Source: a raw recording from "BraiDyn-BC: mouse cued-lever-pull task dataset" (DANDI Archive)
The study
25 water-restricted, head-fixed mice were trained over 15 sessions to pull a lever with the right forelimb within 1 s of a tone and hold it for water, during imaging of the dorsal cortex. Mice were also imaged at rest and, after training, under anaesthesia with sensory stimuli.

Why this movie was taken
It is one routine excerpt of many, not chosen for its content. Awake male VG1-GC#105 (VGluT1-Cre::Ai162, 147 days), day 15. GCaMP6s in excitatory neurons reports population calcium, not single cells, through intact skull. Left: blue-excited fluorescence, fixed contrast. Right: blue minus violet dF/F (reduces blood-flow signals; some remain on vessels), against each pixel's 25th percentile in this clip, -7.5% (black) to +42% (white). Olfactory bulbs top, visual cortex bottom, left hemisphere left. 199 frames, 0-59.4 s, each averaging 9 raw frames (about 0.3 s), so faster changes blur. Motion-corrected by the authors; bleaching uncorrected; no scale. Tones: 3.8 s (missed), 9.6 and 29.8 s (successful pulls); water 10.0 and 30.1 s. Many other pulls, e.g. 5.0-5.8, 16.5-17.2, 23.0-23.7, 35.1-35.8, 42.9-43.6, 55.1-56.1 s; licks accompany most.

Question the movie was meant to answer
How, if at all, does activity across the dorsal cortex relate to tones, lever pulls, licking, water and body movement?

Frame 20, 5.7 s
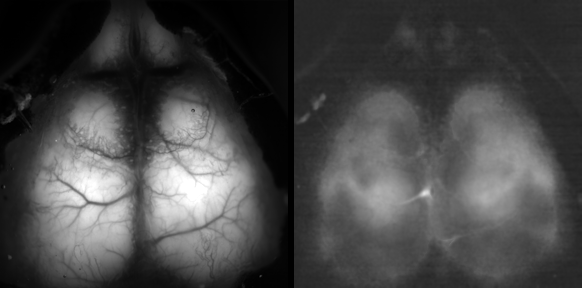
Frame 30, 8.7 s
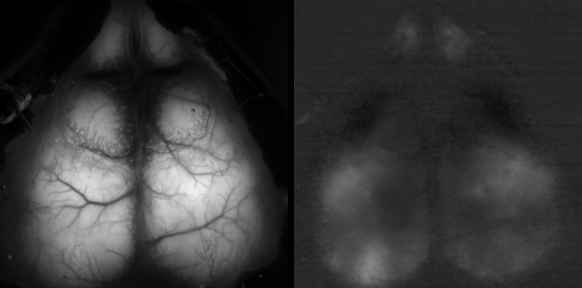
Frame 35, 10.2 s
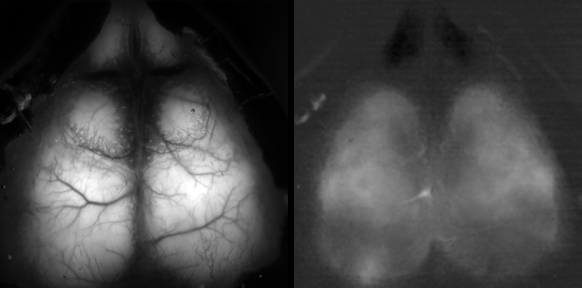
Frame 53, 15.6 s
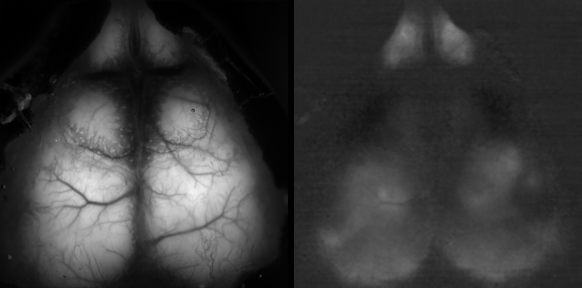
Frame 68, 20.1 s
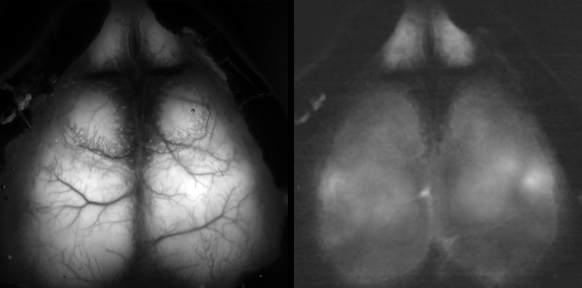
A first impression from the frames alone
The map of the quiet state inverts near 27-29 s. Seen: in early troughs (4.8, 18.6, 21.9, 24.9, 27.0 s) the paired anterolateral bands are darkest while posterior cortex sits higher. From 28.8 s the pattern flips: sensory and often visual cortex are darkest, with the bands near or above reference (28.8, 37.2, 42.3, 54.3 s). Uniform bleaching would lower all areas and cannot alone lift the bands. Inference: the mouse may have changed behavioural state, for example posture, jaw tone, engagement or thirst, so that 'quiet' means a different network state. Region-specific bleaching, baseline choice or a change in blood correction could also do this.

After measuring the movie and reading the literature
Map between lever pulls changes once, cause unknown
In one minute from one mouse, the side-frontal cortex was dimmer than visual cortex in all 6 pauses between lever pulls before 28 s and brighter in all 9 pauses after it; what changed in the animal is untested, and none of five other clips showed as clean a switch.

The cause could not be tested: there is no pupil, face or jaw record here, and the tests I could run did not favour one driver.

What is seen is firm but narrow. Taking one dimmest moment per gap between lever pulls, the anterolateral bands were below visual cortex in 6 of 6 gaps before 28 s and above it in 9 of 9 afterwards. One of the six was not a quiet moment. Moving the regions changed this by at most one gap in either group. Both hemispheres agree, background is flat, and the image moves no more than 0.02 px. My earlier count of 9 and 12 used several minima from one pause and is withdrawn. The difference changes inside a single pause: between 27.3 and 28.8 s the bands rose and visual cortex and bulbs fell. A step beats a line, p 0.008 against surrogates with the same spectrum. Against a single network switch, visual cortex alone steps best at 22.8 s, the bands at 12.9 s, the bulbs at 29.4 s.

Blue light alone shows the flip; the reconstructed violet difference is small and opposite. Raw blue at troughs rises 6% in the bands and falls 3-5% in visual cortex, which excludes bleaching.

The word 'inverts' owes much to the processing. A percentile over the whole clip puts two unlike epochs on opposite sides of zero; with each half's own baseline little remains beyond the first 10 s. Nor is the change special to quiet: active frames move from -3.2 to +3.3.

The most likely cause is a change of arousal or licking drive (45%). Responses shrink after 28 s, long lick bouts give way to short licks (metadata), and the source paper links bulb, retrosplenial and visual signals to the pupil. Against it, the relation to activity amplitude weakens to -0.23 and -0.36 within epochs and is absent in the four other awake movies; the relation to licking does not carry over either; bulb signals do not follow the difference; and load is no different, 1.06 versus 0.91. Ordinary slow wandering of area floors is nearly as likely (35%): the same mouse on day 3 drifts the other way, and the step size is ordinary.

None of five other movies shows so clean a switch (0.76 here, at most 0.33). The nearest work I opened reports arousal-dependent decoupling of anterolateral frontal from posterior cortex, with growing rather than shrinking frontal fluctuations. What is left as new is one abrupt change in mean level, in one minute of one mouse. The full session, with pupil and jaw tracking, would decide.

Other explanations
(a) Ordinary slow, area-specific wandering of floors, which a clip-wide percentile baseline turns into a sign flip: 35%. For: own-half baselines nearly remove it, areas step at different times, opposite drift on day 3, ordinary step size. Against: raw blue moves oppositely in AL and V; step beats line against surrogates.
(b) Suppression of orofacial cortex while licks are withheld, later lost: 8%. AL is low just before early pulls (-6.6, -6.2, -2.9, -3.4, -6.3) and less so in most later ones, but -5.2 before 45.9 s. No jaw measure; does not explain V or OB.
(c) Posture, whisking, sniffing or light: 8%; untestable here.
(d) Haemodynamics or correction: 3%; blue alone flips, violet opposite, but violet is reconstructed and correction is plain 1:1 subtraction.
(e) Bleaching, motion, focus: 1%.

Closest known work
Nearest: PMC10592480 (Shahsavarani 2023; opened in passages). Same: in awake mice the anterior lateral frontal cortex changes its relation to posterior cortex with arousal. Differs: correlations over rest and locomotion, not mean level in a task; frontal fluctuations grow at low arousal, whereas here they shrink. Left as new: at most an abrupt change in mean level between these regions during pauses of a lever task, seen once.
PMC8285666 (Esmaeili 2021; opened in passages): tongue/jaw cortex suppressed while licking is withheld; cue-locked and brief.
PMC5883328 (Shimaoka 2018; opened in passages): arousal shifts baselines differently by area; voltage, running.
PMC7758730 (Jacobs 2020; opened in passages): engagement changes global 3-6 Hz power; faster than this clip resolves.
PMC12307678 (source; opened in passages): pupil-like OB, retrosplenial, visual signals.
PMC9671502 (search listing only; not opened): self-initiated lever pulls.

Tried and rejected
Bleaching, motion, violet origin: rejected. Gradual drift alone: a line explains most variance (439 -> 133), a step more (59), p 0.008. AL trough as undershoot of the preceding AL peak: rho -0.24, p 0.35, no support. Licking, local amplitude and OB as general drivers: fail within epochs or in other movies. Load difference: none. My first trough count was inflated and is replaced. A check output was truncated and its missing tests rerun. ROIs in the three other animals were moved 20 px by eye, not atlas-registered, which weakens the negative comparison there; the two same-mouse clips keep the geometry. The anaesthetised clip has no pull cycle and is a weak control. Could the processing make it? The percentile baseline makes the signs flip around zero; the 60 s excerpt cannot tell a lasting switch from slow wandering; 0.3 s averaging blurs the speed but cannot create opposite changes; dim-pixel damping lowers size in the lateral bands but not sign.

